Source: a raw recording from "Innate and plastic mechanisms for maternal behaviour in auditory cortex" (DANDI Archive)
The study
The authors image calcium in excitatory or inhibitory neurons of the auditory cortex of female mice during pure tones, recorded pup distress calls and calls morphed in tempo. They ask how much cortical sensitivity to pup calls is innate, and how experience with pups and oxytocin shape it.

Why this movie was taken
It is one of many recordings in a co-housing series, in which virgin females living with a mother and litter were tested for pup retrieval every 12 hours and imaged before, at and after first retrieval. This C57BL/6 virgin, still classed as naive, was imaged in vivo 24 h before she first retrieved. Pure tones in half-octave steps were played; sound times are not stored, so brightening cannot be matched to a tone. Two-photon imaging of a calcium indicator (type not recorded) in excitatory neurons; a cell brightens as calcium rises with firing. One grey panel, about 3.9 frames per second, an excerpt of 59.14 s (raw frames 369-602 of 1450). Each frame is a running mean of 3 (0.8 s), lightly smoothed, with fixed contrast, so brief events are blurred. No motion or bleaching correction: shifts of the whole picture may be movement. Scale not recorded; the picture may be rotated or mirrored.

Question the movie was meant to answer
Which excitatory neurons, if any, change in calcium during the tone session, when, and how strongly?

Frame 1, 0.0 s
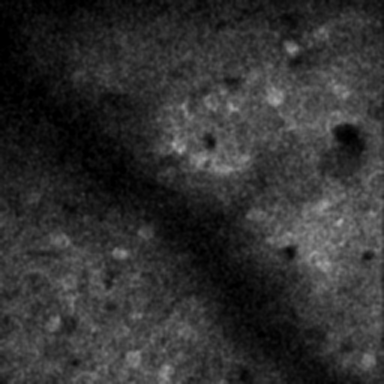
These are excitatory neurons in the auditory cortex of an awake or lightly restrained virgin's brain (her state is not recorded), probably in the upper layers, embedded in a felt of dendrites and axons. When such a neuron fires, voltage-gated channels admit calcium, the indicator binds it and the soma brightens, then fades over a second or so as pumps and buffers clear the ion. In auditory cortex generally, pure tones drive sparse, frequency-tuned and unreliable subsets of these cells, so the session asks which neurons respond before this female has begun retrieving pups.

At this moment the network looks mostly quiet, although one frame gives no baseline for judging activity. A scatter of somata stands only modestly above the diffuse neuropil, and several near the small round vessel form faint rings, as expected when indicator fills cytoplasm but is excluded from the nucleus. Their resting brightness could reflect expression level as much as calcium. The broad dark band dividing the tissue is probably the shadow of a surface vessel that absorbs and scatters light, so neurons beneath it may be active but undetected. Smaller dark holes are probably vessels in cross-section, where unlabelled blood displaces indicator-filled tissue.

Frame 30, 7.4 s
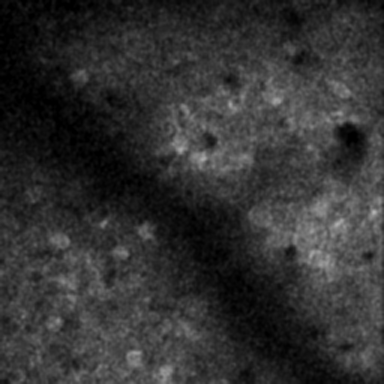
A few excitatory neurons fire one after another while most of the network stays near its starting level, which fits sparse cortical coding. The strongest event is in a compact soma beside a small vessel, well away from the shadow band. Already rising at 0.0 s, it peaks near 1.0 s, is much dimmer by 2.6 s and almost merges with the neuropil by 4.9 s. That course suggests a short burst of spikes admitting calcium, followed by slower extrusion and unbinding from the indicator.

As it fades, a narrow patch bordering the small round vessel brightens at 2.6 s and subsides over the next two to three seconds; it could be a soma's edge or a process. A ring-shaped soma at the shadow's margin roughly doubles in brightness by 3.1 s and then sinks back slowly, so it has probably fired weakly. On the other side of the shadow a short, spindle-shaped process lights up near 7 s while the somata beside it rise only slightly; it is probably a stretch of dendrite. Either tones or spontaneous firing could drive these events.

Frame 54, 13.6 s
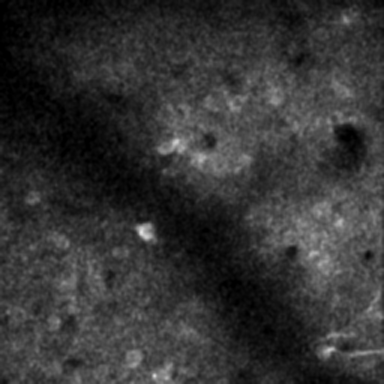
Different excitatory neurons now take turns firing, and the activity reaches their dendrites. A soma at the field's edge, near the largest vessel, brightens from 7.4 s and peaks at 7.9 s. About half a second behind it, a soma beside a small vessel flares to a peak at 8.4 s, with thin processes radiating from it, and is nearly back to its surroundings by 9.5 s. Probably a brief burst spread back into its dendrites and opened calcium channels there. The lag fits a short sequence, two separate inputs or coincidence.

A soma at the shadow's margin follows a different course: it brightens by 11.5 s, dims at 12.5 s and is brighter again at 13.6 s. Renewed calcium entry fits this better than one slow decay.

At 13.6 s a bright node with long, thin branches also lights up across the shadow. A weaker rise near 8.5 s vanished in between, suggesting the same dendrites were active twice. Small somata or processes by the round vessel brighten at the same time, while the wider neuropil changes little, so a small subset is co-active. A shared tone or spontaneous network input could recruit them; a slight focal shift alone would not readily explain such selective brightening.

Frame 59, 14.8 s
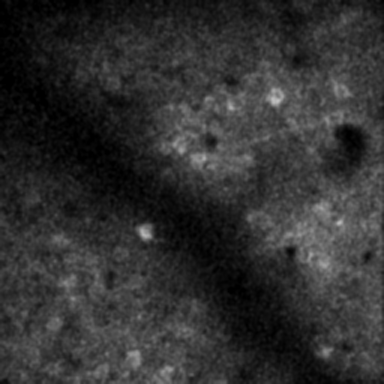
The co-active group breaks up, and another excitatory neuron comes up as it fades. The somata or processes by the round vessel dim within about 0.7 s, and the branches across the shadow all but vanish, leaving a faint node. The soma at the shadow's margin dims more slowly and is still well above its surroundings at 14.8 s, probably because a larger or longer burst left more calcium to clear.

Farther from that vessel, a ring-shaped soma brightens from about 14.3 s and is still rising at 14.8 s while its near neighbours change little. This fits fresh firing, with calcium reported in cytoplasm around a dark nucleus.

A long, thin process, probably a dendrite, also emerges between the round vessel and the largest one. Small vessels sharpen or fade a little, but the resting texture of the tissue is otherwise unchanged, so the loss of the branches is better read as calcium clearance than as tissue leaving the imaging plane.

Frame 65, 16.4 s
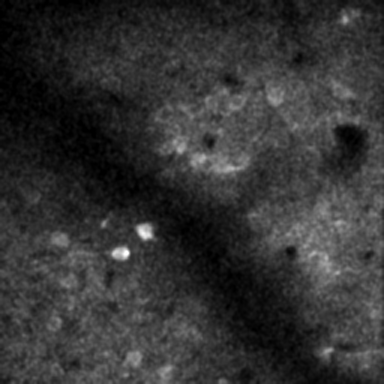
Two neighbouring excitatory neurons beside the shadow are now strongly active, but they started separately. The soma at the shadow's margin, which had been dimming, brightens again from about 15.4 s and stays high from 15.9 s, so renewed firing outpaces calcium clearance. Its neighbour is only faint through 16.1 s, then jumps to match it at 16.4 s. An abrupt rise in one cell fits a burst better than a focal shift and, because averaging spreads onsets, may not yet have peaked. Shared input or coincidence could explain the pairing; one spontaneous sequence or a tone would look the same here.

Elsewhere, the ring-shaped soma fades over about 1.5 s, as expected when firing stops and calcium is cleared. A small soma or process at the far edge brightens gradually from 15.4 s, and a narrow curved band below the small round vessel, probably a process or the rim of a soma, strengthens from 15.9 s. Since faint rings and thin processes are also changing in clarity, slight focal drift may contribute to these weaker changes.

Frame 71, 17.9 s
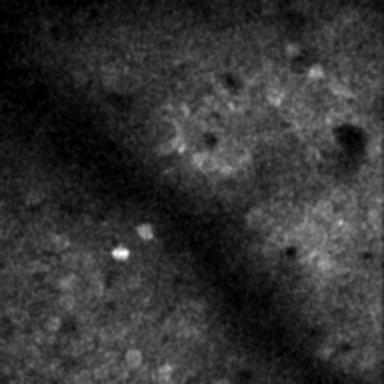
The two neurons beside the shadow now part ways, so their pairing was brief. The soma at the shadow's margin dims steadily from about 16.6 s, as expected when firing slows and calcium is pumped out. Its neighbour continues to brighten until about 16.9 s and is still very bright at 17.9 s, suggesting a larger or longer burst, although display saturation may hide its true peak and early decline.

As the neighbour peaks, a thin process running from it away from the shadow stands out, then is nearly gone by 17.4 s while the soma stays bright. This is probably a dendrite invaded by the burst; thin dendrites generally clear calcium faster than somata because of their high surface-to-volume ratio. A faint soma nearby fades too, so slight focal drift may contribute.

Across the shadow, the compact soma beside a small vessel that fired at the start rises modestly from about 17.2 s, so it has probably fired again. A second soma by the same vessel brightens abruptly at 17.9 s, probably beginning to fire. The far-edge soma returns to its resting level, while the curved band below the round vessel dims only a little.

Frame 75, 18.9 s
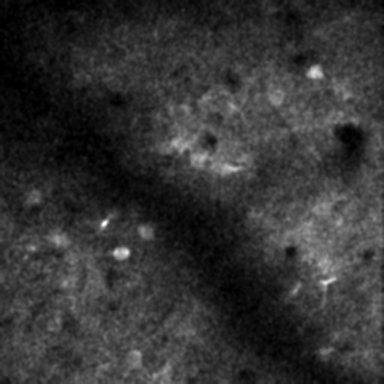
The soma beside the small vessel across the shadow now completes the burst that was starting at 17.9 s. It rises steeply to a peak around 18.4 s and has lost about a quarter of its rise by 18.9 s, so calcium clearance is just beginning. The two neurons beside the shadow keep dimming, as expected when extrusion outpaces new calcium entry.

Thin processes then become prominent. Near that pair, the spindle-shaped spot that lit up near 7 s returns with a fine extension at 18.4 s and strengthens to 18.9 s; it is probably a dendrite crossing the plane. Across the shadow, a branched node and a nearby short process appear abruptly at 18.9 s, close below the small-vessel neuron that flared at 8.4 s, whose soma stays quiet. They lie well away from the branches active at 13.6 s, so these are different dendrites. The curved band below the round vessel brightens again from 18.7 s. Quiet tissue elsewhere keeps its texture, so calcium entering several dendrites at once explains this better than a change of focal plane.

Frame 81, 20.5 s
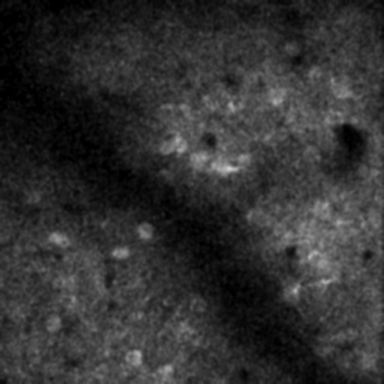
Calcium now clears from most of the recently active cells, while the dendrites across the shadow complete a brief event. The soma beside the small vessel drops from 18.9 s and has lost about three quarters of its rise by 20.0 s. The bright neuron beside the shadow fades more slowly and remains visible at 20.5 s, perhaps because its larger or longer burst left more calcium to extrude.

The branched node brightens until about 19.5 s, joined by a faint long process nearby, then dims. The adjacent short process peaks at about 19.5-19.7 s and broadens into a compact patch with a soft halo, perhaps a small soma or a dendrite running out of the plane. The curved band below the round vessel peaks at the same moment and fades more slowly, and an oval soma on the far side of the shadow rises modestly near 19.2 s. Calcium therefore enters several separate structures within about half a second; shared input could do this, but a shared origin is unproven.

Nucleus-excluding rings sharpen in several places, which need not mean new firing. The tissue's resting texture stays normal, so focal movement can have added little to the main rises.

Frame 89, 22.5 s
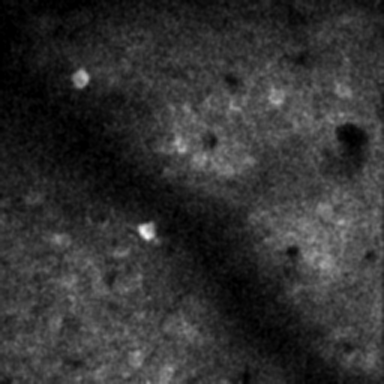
Two excitatory neurons on opposite sides of the shadow now fire almost together. The margin neuron of the earlier pair had continued to dim until about 21.5 s, is slightly brighter at 21.8 s, then jumps by 22.3 s and is still rising at 22.5 s, so renewed calcium entry has overtaken clearance. A short process emerges beside it, possibly a dendrite invaded by the burst. Its former partner fades, so the two are not locked together.

The second soma, at the shadow's far margin, goes from undetectable at 21.8 s to a bright, faintly ringed cell by 22.3 s. It is the ring that rose weakly near 3 s, so this neuron fires again, and more strongly. Its disappearance in between shows that quiet neurons in this dim tissue can escape detection. Shared input, a tone or coincidence could explain the timing, which averaging blurs.

Meanwhile the dendritic node vanishes by about 21.2 s, the compact patch beside it fades to a faint trace, and the curved band below the round vessel dims gradually, as expected from calcium clearance. Several rings blur as the tissue shifts slightly, so movement may contribute to the weaker changes.

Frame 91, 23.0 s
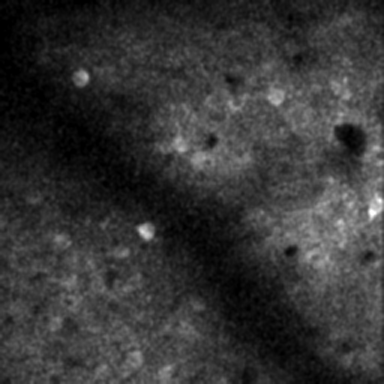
A third excitatory neuron begins firing as the pair flanking the shadow passes its peak. The soma at the field's edge, near the largest vessel, which fired near 8 s, is barely distinct at 22.5 s, brightens by 22.8 s and is strongly lit at 23.0 s. Its tapered end is brightest and its middle dimmer, as expected if calcium is reported in cytoplasm around a nucleus and into the base of a process. The rise is steep and may be unfinished. It lags the pair by roughly half a second, so a sequence, a later input or coincidence are all possible.

Both paired somata dim by 23.0 s, the one at the far margin more clearly, so clearance now probably outpaces calcium entry.

The neuropil around the new cell brightens with it, as a mesh of fine strands and small spots that weakens with distance. Local dendrites and axons are therefore probably taking up calcium together with the soma, and their glow fills in the shadowed lower part of the large vessel. Vessels and resting texture elsewhere stay in place, so a focal shift does not easily explain it.

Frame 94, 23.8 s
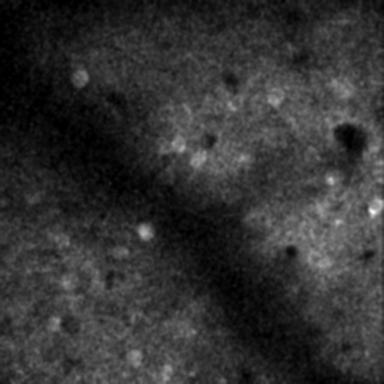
The edge neuron's burst proves brief. It brightens a little more to peak around 23.3 s, so its rise was indeed unfinished at 23.0 s, then dims by 23.6 and 23.8 s as clearance overtakes calcium entry. Its dim middle shows more clearly as it fades, supporting a nucleus that excludes the indicator. The pair flanking the shadow also keeps dimming, the far-margin soma more fully, with no sign of renewed firing in either.

As the edge neuron peaks, a small compact spot just below the largest vessel brightens and stays bright to 23.8 s. A thin strand leads from it toward the shadow at 23.3-23.6 s, then nearly disappears. It could be a small soma or a dendritic node with its branch, with calcium clearing first from the thin process.

Neuropil around the edge neuron peaks with it, about a third above its resting level and more close by, the broadest neuropil rise so far. Afterwards it dims together with the soma. Such a patch of active dendrites and axons means that more cells or inputs were engaged than the few bright somata show.

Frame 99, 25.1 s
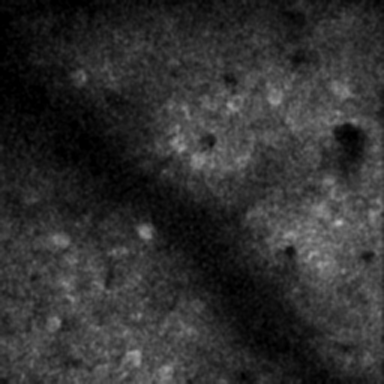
Calcium clears from the recent bursts, and no strong new one begins. The edge neuron loses most of its signal by 24.3 s and is almost lost in the neuropil by 24.6 s. The compact spot below the largest vessel fades more slowly: it has lost more than half of its rise by 24.6 s, but a dim, broader patch remains at 25.1 s. The far-margin soma fades gradually into a faint ring, while the margin neuron on the other side is still clearly bright at 25.1 s, perhaps because its larger calcium load takes longer to extrude.

The largest vessel's shadowed lower part darkens again as the edge neuron, the spot and the neuropil between them dim. This is the expected end of a local calcium surge, because the vessel and the quiet tissue around it stay in place.

On the margin neuron's side, the oval soma farther from the shadow brightens modestly from about 24.3 s, as it did near 19 s, possibly through weak firing. A neighbouring soma resolves into a ring and then dims, so a slight focal change is an alternative for this small rise.

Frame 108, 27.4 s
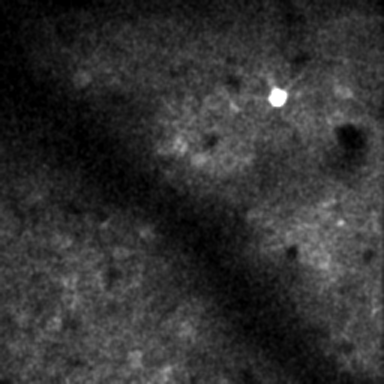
One excitatory neuron now fires the strongest burst so far. A faint nucleus-excluding ring between the small vessels and the largest one, the same soma that rose modestly near 15 s, is slightly brighter by 26.6 s, then saturates the display by 27.1 s and remains saturated at 27.4 s. Many closely spaced spikes probably admitted calcium faster than pumps could remove it. The dark nucleus disappears, perhaps only because saturation and glow from surrounding cytoplasm hide it; saturation also conceals the peak.

Fine processes radiate from the soma at 27.1 s and persist at 27.4 s, probably dendrites invaded by back-propagating spikes. The tissue shifts slightly at the same time, but that cannot explain so large a rise confined to one cell. No other soma joins it.

Just before, at 25.9-26.4 s, the neuropil far across the shadow brightens by 10-17% over a broad patch, with a small node and fine strands in it but no bright soma. Local dendrites and axons are probably active there. The margin neuron sinks close to its resting level by 26.6 s as its calcium clears, and the oval soma fades too, leaving its weak firing unproven.

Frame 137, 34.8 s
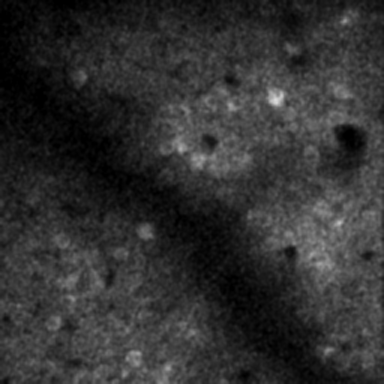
The strongly active neuron fires at least twice. Its first burst is only partly cleared by 28.7 s, when the soma is well below saturation and its dendrites have disappeared. By 29.4 s it saturates again and the same fine processes reappear, probably because renewed spikes invaded them. The tissue looks similarly placed throughout, so focal movement does not easily explain the dip.

The second episode lasts longer. The dendrites fade by 31.2 s, but the soma stays at or near saturation until about 33.0 s, so further spikes or slow clearance of a large load are both possible. It is only slightly reduced at 33.5 s, then falls clearly by 34.8 s.

During this, the two neurons flanking the shadow rise together for a second time, both peaking at 31.7 s. The margin neuron then fades slowly, while the far-margin soma peaks again at 33.0 s and recedes by 34.1 s. The margin neuron's former partner rises modestly at 33.0 s. Near the shadow's other end, the branched node of 13.6 s lights up with its long process at 33.8-34.6 s. Repeated pairing hints at shared input but does not prove it. A small spot near the field's edge is bright at 34.8 s.

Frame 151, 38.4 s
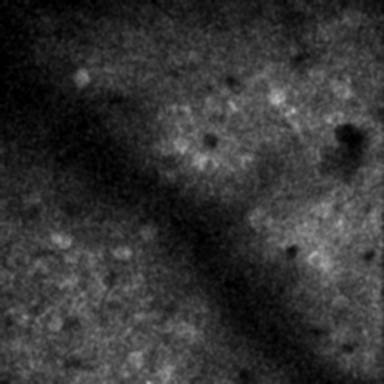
Calcium continues to clear from the strongly active neuron, then rises once more. Its soma sinks to a faint nucleus-excluding ring by 36.6 s, brightens from 37.1 s to a peak near 37.6 s, and drops again by 38.4 s. A few further spikes probably explain this; the rise is well below its saturated bursts and no dendrites light up with it.

The far-margin soma nearly disappears from 35.3 to 36.6 s, begins to rise at 37.1 s with the strong neuron, peaks near 38.1 s and stays raised at 38.4 s as the strong neuron dims. They start together but fall at different rates. Across the shadow, the margin neuron fades toward the neuropil while the oval soma farther from the shadow, now looking two-lobed, brightens from 37.1 s. The margin neuron's former partner rises only from 38.1 s.

At 38.4 s a beaded strand, probably a dendrite or axon, emerges beside the strong neuron. It is still brightening, and quiet tissue elsewhere keeps its texture, so calcium entry is more likely than the strand simply moving into focus.

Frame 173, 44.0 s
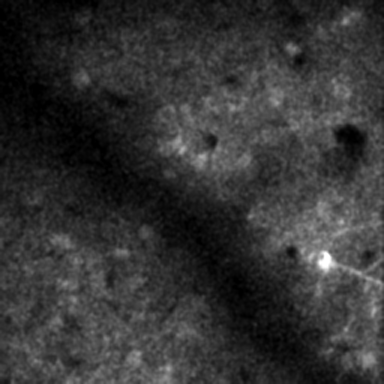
One excitatory neuron beside a small vessel now fires a strong burst that fills its dendrites with calcium. It is the cell that flared at 8.4 s. It shows no build-up through 43.0 s, then its soma nears saturation by 44.0 s, beside a nucleus-excluding ring that is not itself lit. A stout process from it runs toward the field's edge and finer strands appear around it, so spikes probably invaded much of its arbor. Some strands may belong to other cells. The tissue looks similarly placed at 43.0 s, so a focal shift does not easily explain the event.

Before this, weaker activity passed between cells. Near 38.9 s the soma that burst at 18.4 s fires again, more weakly, while the beaded strand brightens to about twice its resting level and a soma above the largest vessel peaks at 39.4 s. Somata or processes by the round vessel brighten at 39.4-40.7 s, and the far-edge structure peaks at 40.7 s; both fade by about 42 s. The far-margin soma nearly vanishes and returns modestly at 43.0 s. Two others rise modestly, one near the shadow's other end from 40 s and the compact soma that fired at the start from 42 s, probably through weak firing.

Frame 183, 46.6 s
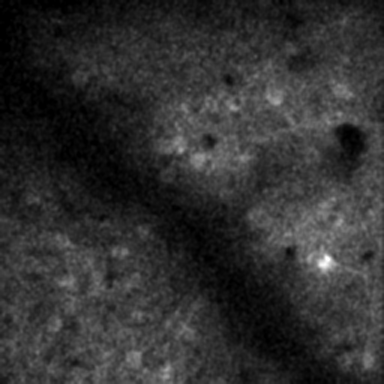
The strongly active neuron finishes its burst, and its dendrite reaches rest before its soma. Its rise was unfinished at 44.0 s: by 44.5 s the soma saturates and hides a small dark spot, perhaps part of the nucleus, while the stout process reaches its brightest. The finer strands and the fork are lost by about 45.3 s, and the stout process keeps less than a sixth of its rise by 45.6 s and only a faint trace at 46.6 s, when the soma still holds about half of its visible rise. Saturation hides the soma's early fall, but the process is clearly at rest first. This order fits faster extrusion from thin branches, whose surface-to-volume ratio is high. With no rebound visible, spiking has probably slowed or stopped.

Across the shadow, the margin neuron's former partner brightens modestly at 45.3-45.8 s and then dims, probably through weak firing. The two modestly raised somata dim slowly: the compact one nears its resting level by 46.1 s, while the one near the shadow's other end is still slightly raised. Gradual calcium clearance fits both. Rings sharpen elsewhere, but quiet tissue stays well matched, so little of this need be focal drift.

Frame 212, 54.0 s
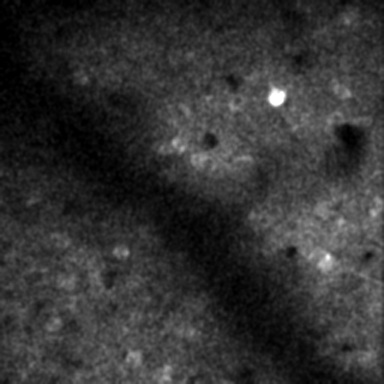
The excitatory neuron that fired so strongly from 27 to 34 s is bursting again and still dominates the visible activity. Its cytoplasm is bright around a dark nucleus at 47.9 s, then saturates from 48.1 s as several long, thin dendrites light up around it, most fully near 48.4 s. This supports the idea that saturation had hidden the nucleus. At 50.2 s a long, thin process extends toward the largest vessel, probably another dendrite invaded by spikes; it is fainter by 51.5 s. The soma falls below saturation at 52.0-52.7 s but is brighter again from 53.3 s, so renewed firing probably interrupts clearance, as in its earlier episode.

The neuron that burst at 44 s clears to near the neuropil by 49.5 s, rises briefly at 52.2 s, and after falling back brightens again at 54.0 s. A strand beside it also reappears then, so firing is likely. The far-edge structure that was active at 16 and 41 s flares at 52.5 s, more strongly than before, and is largely dim by 54.0 s, as the edge neuron of 23 s rises weakly. These staggered events again suggest sparse recruitment, by tones or spontaneous input.

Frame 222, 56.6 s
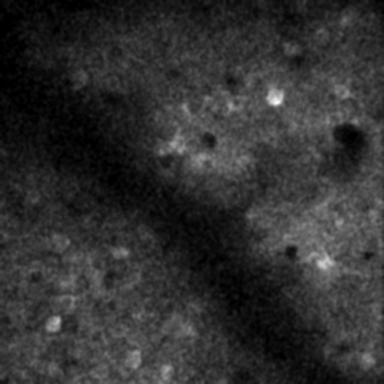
The neuron beside the small vessel that burst at 44 s fires strongly again, so its modest rise at 54.0 s was the start of a burst, blurred by averaging, rather than isolated weak firing. By 54.5 s its soma partly saturates and the stout process toward the field's edge lights up again, supporting dendritic invasion by spikes. The outer part of the process is nearly lost by 55.8 s, when the soma still holds more than half of its rise, so the soma again clears last.

Across the shadow, the bright neighbour of 16.4-17.9 s rises at 54.5-54.8 s and then fades, while the margin neuron beside it stays quiet. Another soma, farther from the shadow on that side, jumps at 55.3 s, peaks near 55.8 s and is clearing by 56.6 s, consistent with a brief burst. The repeatedly active neuron stays bright until about 55.8 s, then dims.

Near the shadow's lower-lying end, beyond the small-vessel neuron, the branched node of 13.6 s and nearby strands appear at 54.5 s and fade by 55.3 s. Their return at the same place favours dendritic calcium entry, although a slight tissue shift may contribute.

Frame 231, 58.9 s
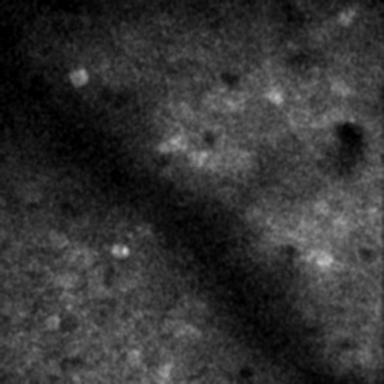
Firing passes to two other excitatory neurons while calcium clears from the cells that led the last few seconds. The far-margin soma is only faint at 57.9 s, stands out by 58.1 s, peaks near 58.6 s and is still raised at 58.9 s, consistent with a moderate burst. It is the cell that rose at 22.3, 31-33 and 38 s, so it is active again. Across the shadow, a two-lobed structure brightens abruptly by 58.9 s after barely changing. Its place is that of the margin neuron's former partner, bright at 16.4-17.9 s and again at 54.8 s, and not of the oval soma that looked two-lobed at 37 s. It is probably one neuron with a dim nucleus, and its peak may not be reached.

The repeatedly active neuron rebounds slightly at 57.3-57.6 s, probably with a few more spikes, then fades by 58.6 s. The soma that burst at 55.8 s returns to its resting level. The neuron beside the small vessel stays moderately raised.

At 58.9 s that vessel blurs, a dark hole emerges elsewhere and the tissue shifts, so movement may exaggerate both the two-lobed rise and the final fading.

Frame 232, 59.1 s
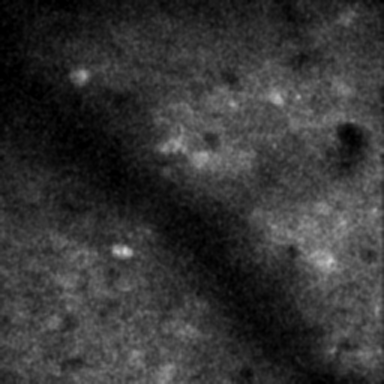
No new burst begins in this last quarter-second. The two-lobed neuron across the shadow still brightens a little and looks slightly broader, its lobes less separate, so calcium entry has not yet been overtaken by clearance. The far-margin soma dims slightly with a blurrier edge, and the neuron beside the small vessel is little changed.

The tissue moves and changes focus more here than anywhere else in the minute: the vessels and bright cells shift together, a soma by the round vessel becomes better defined, and a tiny spot emerges elsewhere. These small changes are better read as movement than firing, and part of the two-lobed neuron's rise may be too.

Over the minute, only a small subset of excitatory neurons showed clear calcium rises, mostly one or two at a time. Two burst strongly and repeatedly, with dendrites involved; several others fired more than once but briefly or modestly. Twice a patch of neuropil brightened as well, so more cells or inputs were active than the bright somata show. This fits sparse recruitment in this still-naive female, but without sound times, tone responses cannot be separated from spontaneous firing.

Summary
Excitatory neurons in this auditory cortex take turns firing. Spikes admit calcium, the indicator brightens, and clearance then dims the cell over one to several seconds. Many are the same cells returning. The neuron beside a small vessel bursts at 8.4 s, again at 44.0-44.5 and 54.5 s, with calcium filling a stout process, probably a dendrite. Another soma fires modestly near 15 s, then dominates: it saturates at 27.1-27.6, 29.4-33.0, 48.1-51.5 and 53.3-54.0 s, with dendrites lit.

Two neighbours beside the vessel shadow overlap at 16.4-17.9 s, then part ways. The bright one rises again at 33.0, 45.6, 54.8 and 59 s. The far-margin soma across the shadow rises at 3.1, 22.5, 31.7, 33.0, 38.1 and 58.6 s.

The neuropil is mostly steady, but it surges around an edge neuron at 23.3 s, by about a third or more, and more weakly across the shadow at 26.1 s with no bright soma. Quiet tissue stays well matched through these events; clear movement comes only at 58.6-59.1 s.

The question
The movie answers this partly. A small subset of neurons shows clear calcium rises, usually one or two at a time. The strongest are the dominant neuron and the one beside the small vessel, at the times above. Clear briefer bursts occur in other cells at 1.0, 7.9, 11.5-16.9, 18.4, 22.5, 23.3, 52.5 and 55.8 s, with weaker repeats such as 31.7 and 38.9 s and the last rises at 58-59 s. Strength can only be ranked: saturation hides peaks, and averaging blurs onsets. Without sound times, tone responses cannot be separated from spontaneous firing, and nothing here shows an effect of pup experience.

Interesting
1. The small-vessel neuron's process reached rest before its soma after the two large bursts (44.5-46.6 and 54.5-55.8 s), but the two fell together after the smaller one at 8.4 s. The difference may reflect faster extrusion from thin dendrites, or a larger load that saturates the soma's indicator and the display. I am fairly confident of the order, less of the cause. Fast, unsaturated line scans along soma and dendrite over graded bursts would test it.

2. Two separate branched nodes brightened without an identifiable parent soma. One, near the end of the shadow, recurred near 8.7, 13.8, 34, 44 and 54.5 s; the other, just below the small-vessel neuron, lit up once at 19.5 s while that soma was quiet. They could be local dendritic events or dendrites of neurons firing out of plane. I am moderately confident that calcium, not focus, changed, because quiet tissue kept its texture, but have low confidence in the cause. Volumetric imaging with a calcium-insensitive reference label would separate these.

3. The margin neuron shared a burst with its neighbour at 16.4 s and with the far-margin soma at 22.5 and 31.7 s, yet each also fired alone. They may share some input without being tightly coupled; over the minute the margin and far-margin traces were no more alike than after shifting one in time. I am moderately confident of the separation. Correlating motion-corrected traces over repeated timed tones and silence would test it.

